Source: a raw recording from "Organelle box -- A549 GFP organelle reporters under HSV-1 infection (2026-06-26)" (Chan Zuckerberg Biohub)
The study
Live A549 human lung adenocarcinoma cells, each well carrying one GFP-tagged organelle marker, are left uninfected or infected with mCherry-tagged herpes simplex virus 1 at MOI 3 and filmed on a spinning-disk confocal. With this marker there are 9 uninfected fields (well A1) and 32 infected fields (wells B1, C1); fields of one well may overlap and are not independent replicates.

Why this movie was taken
It is one field of the uninfected control, for comparison with infected wells; nobody chose it for what it shows. Top left: GFP-tagged NPM1, a nucleolus marker, as a maximum projection that may not span the cells' whole depth. Top right: label-free phase, one plane. Bottom left: the virus's mCherry channel, one plane; no virus was added here. Bottom right: Hoechst (DNA), one plane. Seven frames, at 0, 3, 6, 9, 12, 15 and 18 h after virus was added to the infected wells; 0.352 µm per pixel. Cells can move, divide or detach unseen between frames. Fluorescence has gamma 0.7 and fixed contrast, and the brightest parts can saturate. Bleaching, drift and focus are uncorrected.

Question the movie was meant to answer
Without virus, what do the NPM1 signal, the nuclei and the cells look like over 18 h, and does anything change?

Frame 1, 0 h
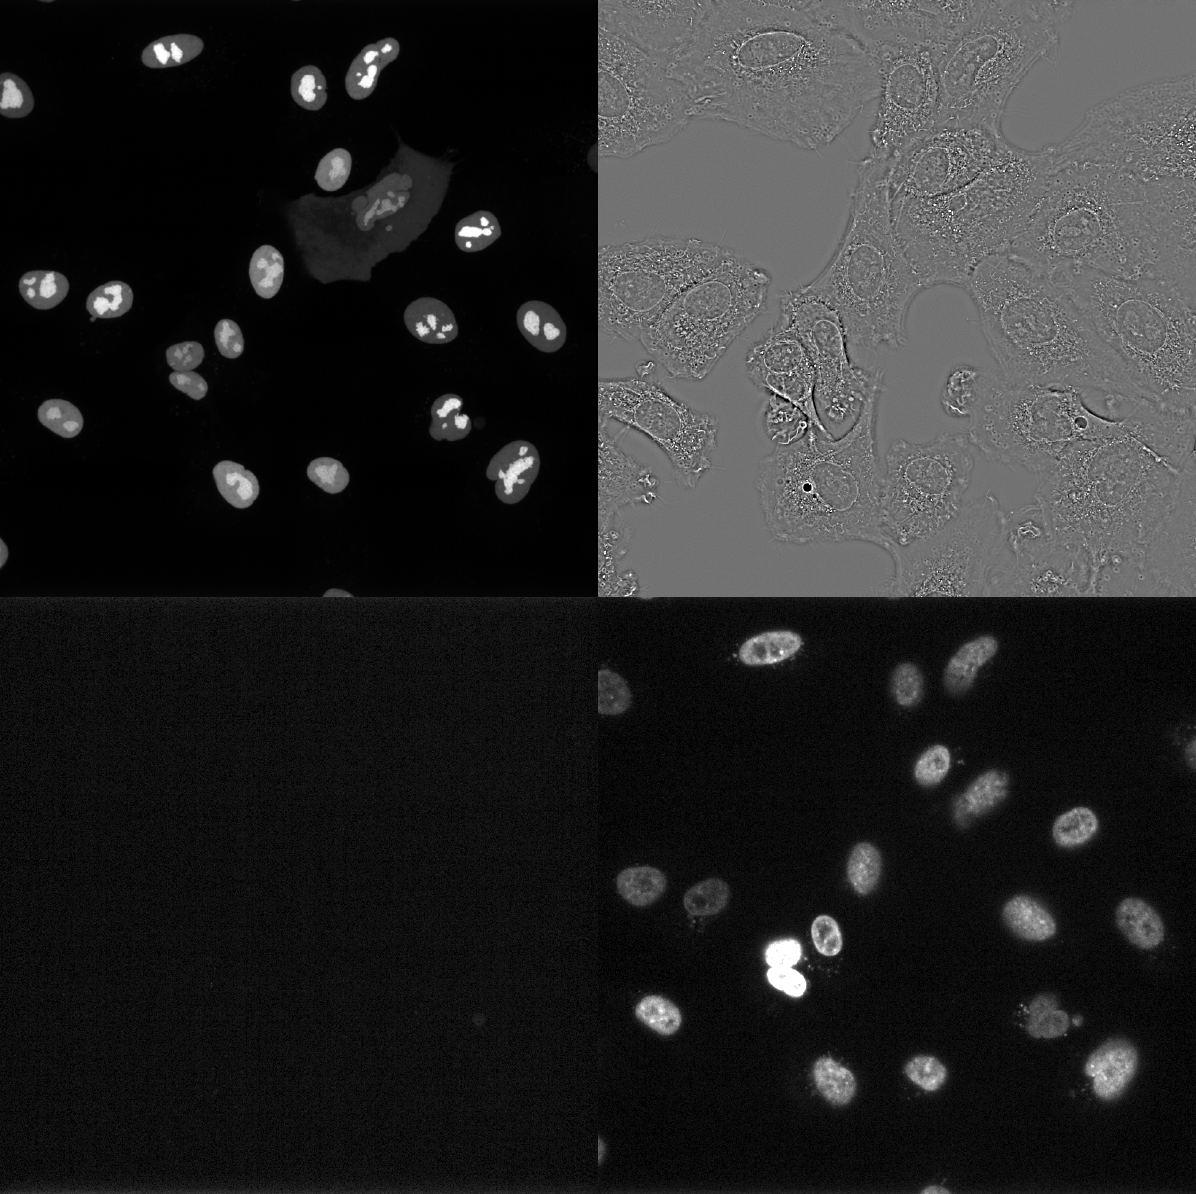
These A549 lung carcinoma cells carry GFP-tagged NPM1, a protein that in other work forms pentamers and condenses with ribosomal RNA and proteins into the nucleolus's outer granular layer, where ribosomal subunits are assembled (PMC5827731). It exchanges with a nucleoplasmic pool and shuttles to the cytoplasm, so its distribution reports nucleolar organisation. HSV-1 is known to redistribute NPM1 and other nucleolar proteins (PMC3019417); this virus-free field asks what cells do without it.

At the start, most cells are spread, in a subconfluent sheet, and in interphase: their nuclei are intact, with NPM1 concentrated in one to several irregular, often lobed nucleoli above a weaker nucleoplasmic pool. Hoechst-poor areas in several nuclei fit nucleoli displacing chromatin. The cells fall into two groups: in about half, nucleoli hold NPM1 at roughly four to six times the nucleoplasmic level, in the others only about twice, above a stronger nucleoplasmic pool. So cells differ in how NPM1 is partitioned, not only in how much they make; the cause is unknown.

The population is not uniformly healthy-looking. One cell has NPM1 throughout its cytoplasm and an irregular nucleus with small bodies beside it, perhaps from a leaky envelope or abnormal mitosis. Two small, abutting nuclei have very intense Hoechst and weak NPM1; they could be recent daughters or dying cells. A lower cell has a deeply notched nucleus. The mCherry channel is essentially empty; its one faint spot matches a round body also visible in GFP and Hoechst, so autofluorescence or bleed-through is likelier than virus.

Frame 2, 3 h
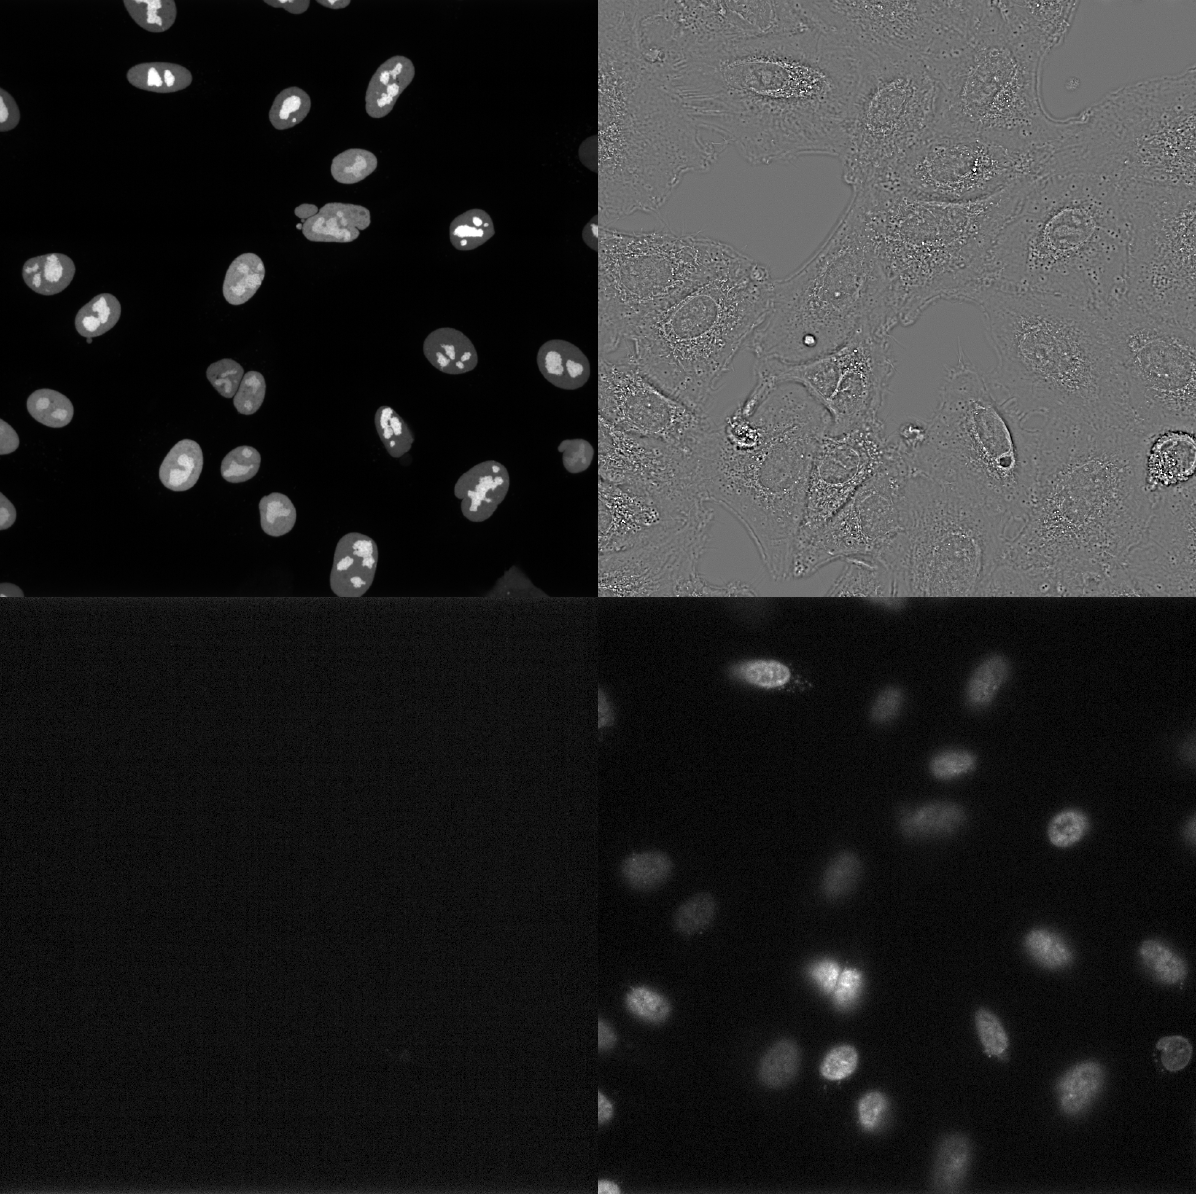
Between 0 and 3 h the most informative change is in the cell that had NPM1 throughout its cytoplasm: the protein is now confined to its nucleus, which looks brighter and still has lobes and small bodies beside it. The nuclear signal now nearly equals the whole-cell signal at 0 h (about 90%), so the existing NPM1 moved in rather than new protein being made. Two histories fit. The nucleus may have ruptured, resealed and re-imported NPM1; in other work interphase ruptures are sealed by ESCRT machinery (PMC8657813). Or the cell was leaving a failed division at 0 h, which would also explain its dim, threadlike nucleoli then and its single nucleus, nearly twice the usual area now. Being spread with visible nucleoli does not exclude late mitotic exit.

A spread cell at the lower edge also has cytoplasmic NPM1, but its nucleus lies outside the field, so mitosis and leakage cannot be told apart. At the left edge a nucleus enters with only a faint nucleolar patch above an even nucleoplasmic pool.

Most other cells keep compact, bright nucleoli while migrating in different directions and spreading into gaps. The abutting pair persists with nucleoli and looks larger, which argues against imminent death; the Hoechst dimming comes with blur across the field, so focus contributes. The notched nucleus has elongated, and the round body stayed with it, perhaps as engulfed debris. One cell at the right edge is rounded, with an intact, lobed nucleus: stressed or detaching, perhaps, but not in metaphase.

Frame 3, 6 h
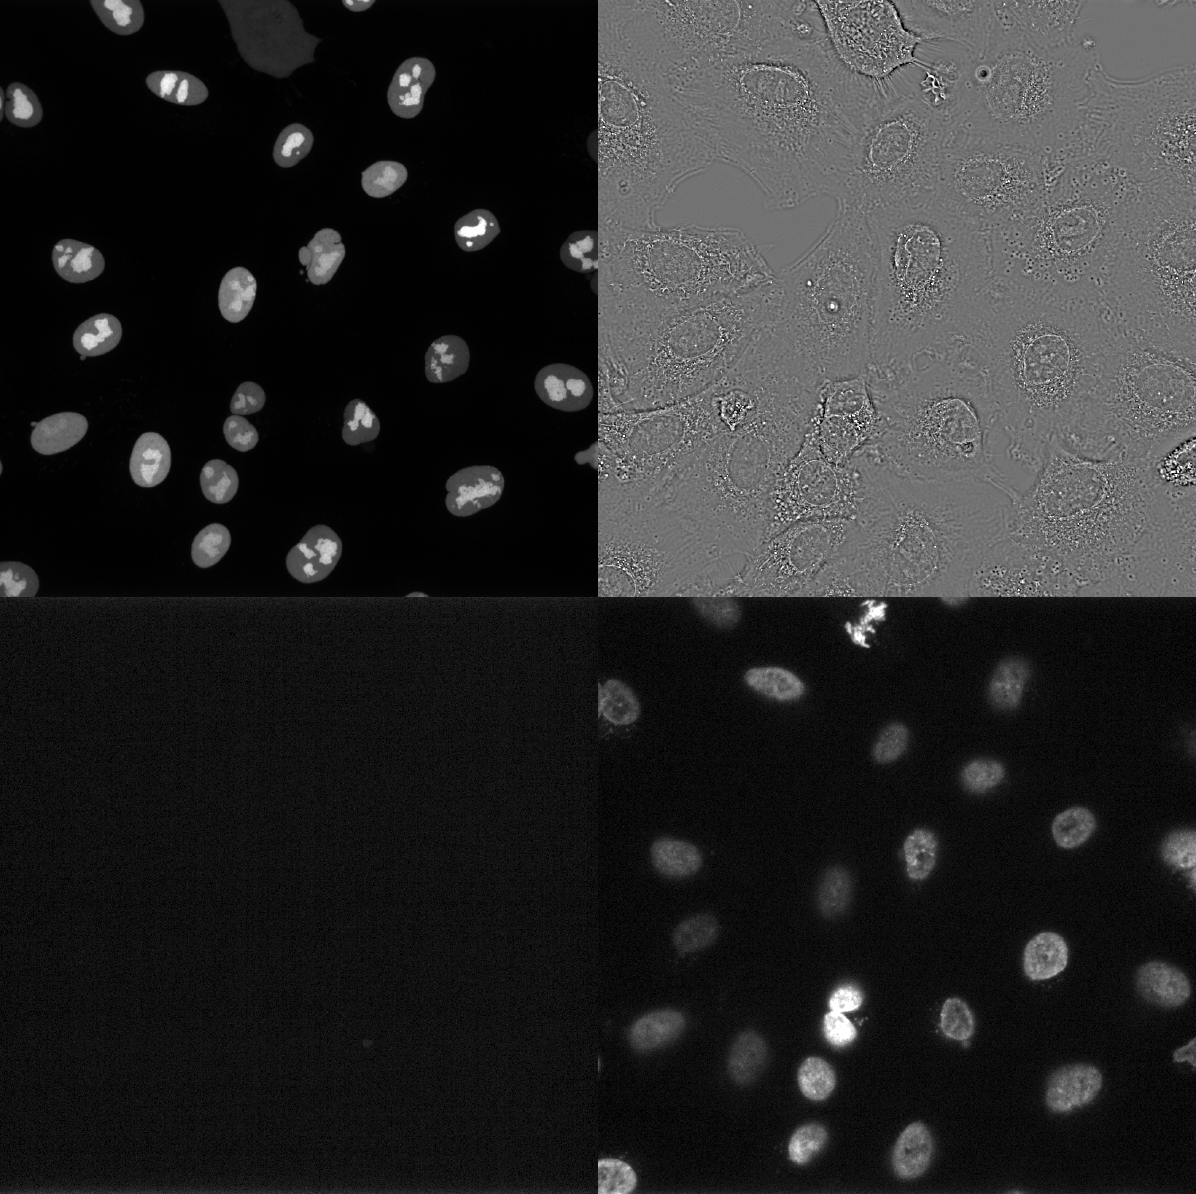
One cell at the upper edge has entered mitosis: its chromosomes are condensed into an intensely Hoechst-stained, irregular cluster not yet aligned on a plate, which fits prometaphase, and NPM1 fills the whole cell with no nucleoli. In other work, mitotic kinases, including CDK1, shut down rRNA synthesis and phosphorylate NPM1, so nucleoli disassemble and envelope breakdown frees the protein. The cell remains angular, with fine retraction fibres.

A cell at the left has a smooth interphase nucleus in which NPM1 is almost even, with one faint nucleolar patch and a small bud. It is probably the faint-nucleolus cell that was cut by the left edge at 3 h, having moved further in: nucleoplasm and patch have the same levels as then. The neighbour with two clear nucleoli would then have left the field. The alternative, that this neighbour lost its nucleoli within 3 h, would also require a larger nucleus and a new bud. So this is more likely a standing difference between cells than a new response.

Elsewhere nucleoli persist, and the misshapen nucleus has compacted while retaining NPM1, consistent with a sealed envelope. The rounded cell at the right edge is now mostly outside the field; the visible part of its nucleus is tapered, but it is cut off, so shrinkage or deterioration cannot be judged. mCherry stays empty apart from the round body's spot.

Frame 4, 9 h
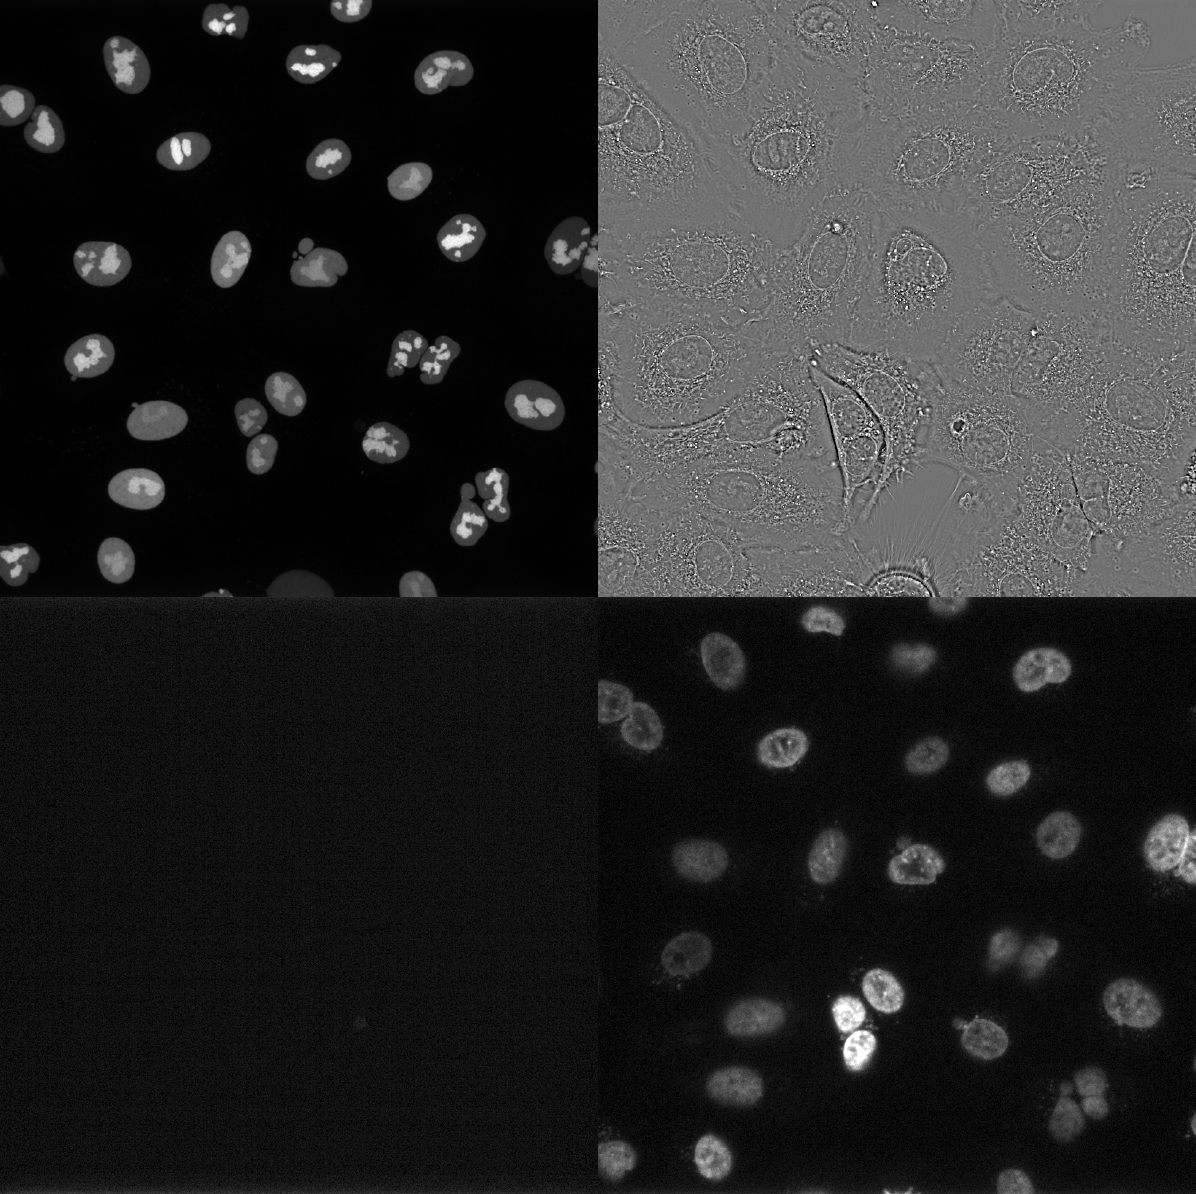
Cells are now completing division and rebuilding nucleoli. Two nuclei in the right half have each been replaced by a close pair of smaller, lobed nuclei with several compact NPM1 bodies, so these are probably daughters of divisions that occurred between frames. In other work, falling CDK1 activity at mitotic exit restarts rRNA synthesis and NPM1 rejoins nucleoli. One daughter carries a small body with NPM1 and weak Hoechst against its tip, either a bud of the nucleus or a micronucleus from missegregated chromatin. The upper prometaphase cell is gone; two nuclei with bright nucleoli nearby may be its daughters.

A cell at the lower edge is rounded, with retraction fibres and diffuse NPM1: probably mitotic, though only a sliver of its Hoechst is visible.

The left cell with faint nucleolar patches has migrated about 35 µm and remains in interphase, its NPM1 pattern unchanged, so it is neither entering mitosis nor visibly getting worse. The misshapen nucleus keeps NPM1 out of its cytoplasm, with its notch and satellite bodies persisting, though its nucleoplasm is about 30% dimmer than at 3 h; a change in nuclear thickness could contribute. Cells have closed the upper-left gap, and mCherry stays empty except for the debris spot.

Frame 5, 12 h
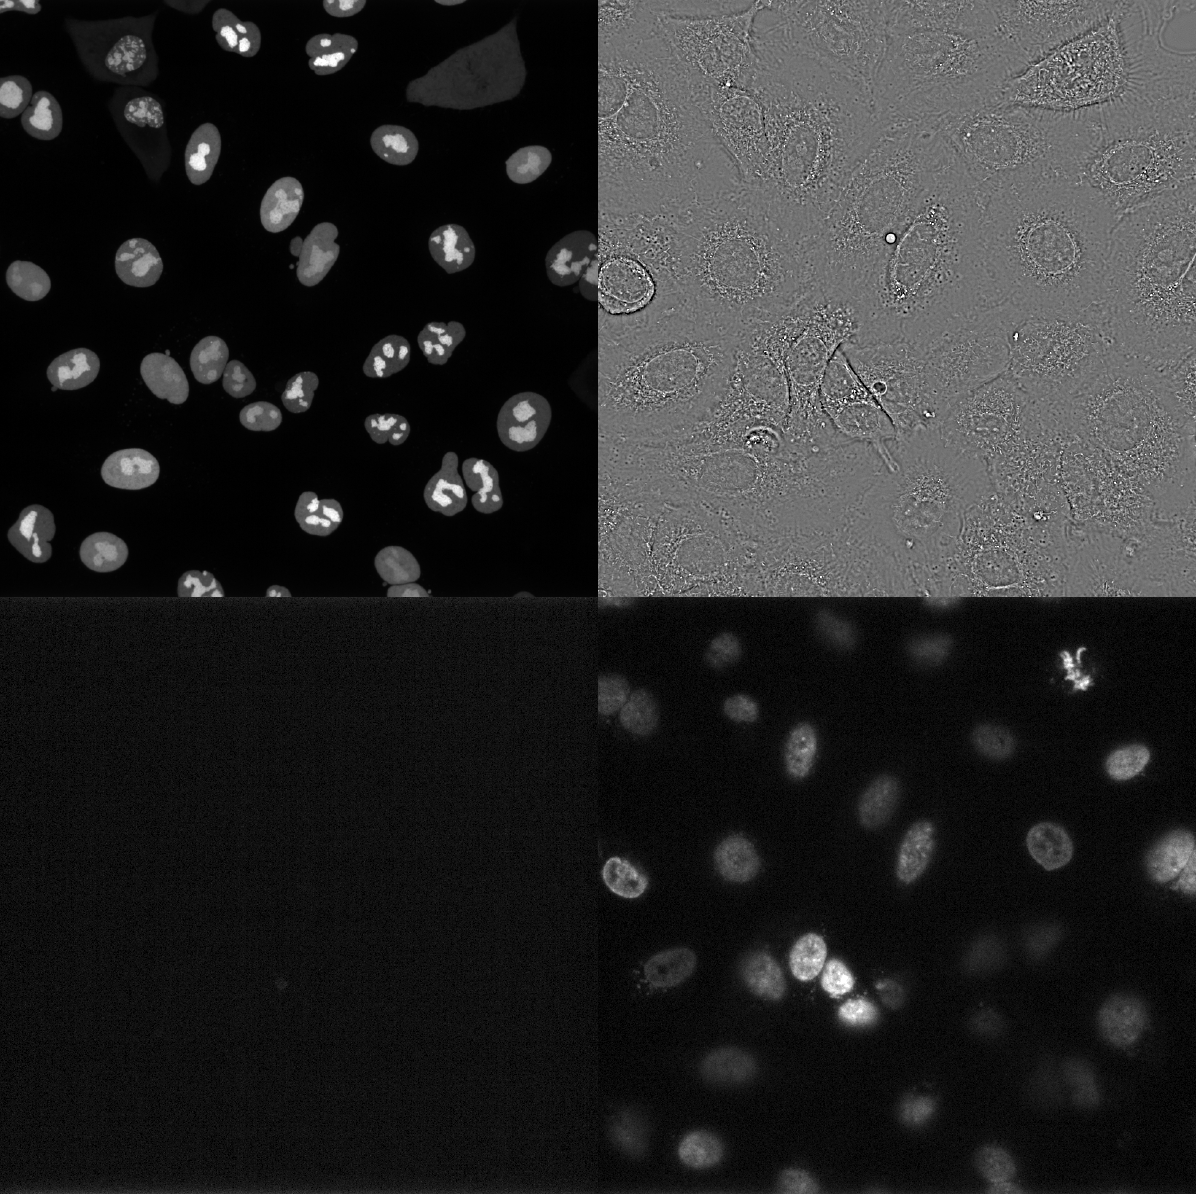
Proliferation continues, and this frame catches both ends of mitosis. Near the upper left, one nucleus has been replaced by two smaller ones, each holding many small NPM1 bodies, while weak NPM1 remains in both cytoplasms. These are probably daughters just out of mitosis: in other work, reforming nuclei import NPM1 and small prenucleolar bodies feed or fuse into larger nucleoli. The more compact nucleoli in the 9 h daughters fit a later stage.

The bean-shaped nucleus at the upper right has entered mitosis, with scattered condensed chromosomes and NPM1 throughout a still-angular cell, probably prometaphase. At the left edge a cell has rounded while its nucleus still holds NPM1; its nucleoli are faint and Hoechst is dense at the nuclear rim, so it may be in prophase. The nucleus beside the debris appears to have divided too, the debris remaining by one probable daughter. The lower-edge rounded cell is gone. A four-lobed nucleus nearby may come from it, but at about 176 µm², against roughly 100 for the new upper-left daughters, it is large for one daughter: division may have failed, or it is another cell. The small body on one 9 h daughter is now a lobe continuous with its nucleus, which favours a bud over a separate micronucleus.

The faint-nucleolus cell remains in interphase with faint patches, so its state is lasting. The misshapen nucleus has elongated but retains NPM1, and mCherry shows only the debris spot.

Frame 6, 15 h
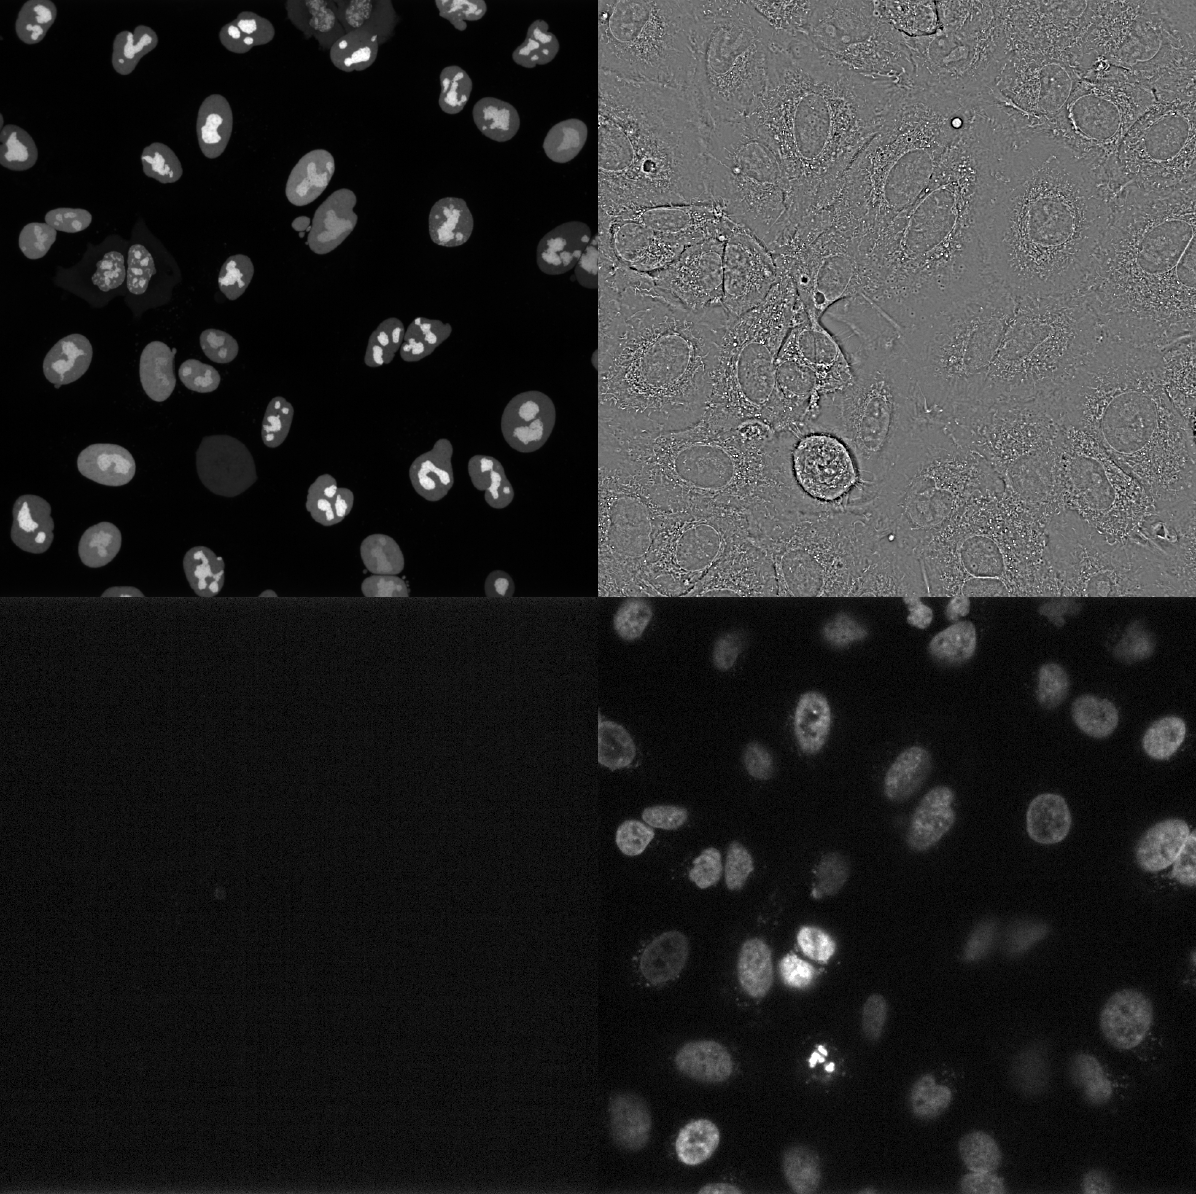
Proliferation continues. At the left, two neighbouring nuclei have each been replaced by a pair of smaller ones. The one in the cell already rounding at 12 h gave daughters with consolidated nucleoli, while the other pair still holds many small NPM1 bodies and cytoplasmic NPM1, so it probably divided later. A similar pair sits at the upper edge.

The 12 h upper-left daughters probably became two nuclei with compact nucleoli and no visible cytoplasmic NPM1, supporting nucleolar consolidation and completed import within 3 h. The prometaphase cell is gone; two lobed nuclei nearby may be its daughters.

Below centre, a rounded cell has uniformly diffuse NPM1 and several intense Hoechst clumps. Its smooth outline fits prometaphase cut by one plane, though abnormal mitosis or early death is possible. It is probably the Hoechst-bright neighbour of the abutting pair, since that interphase nucleus is no longer found.

The faint-nucleolus cell is unchanged, and the misshapen nucleus keeps NPM1 and its satellites. The debris appears to travel with one nucleus, suggesting uptake or attachment; mCherry is otherwise empty.

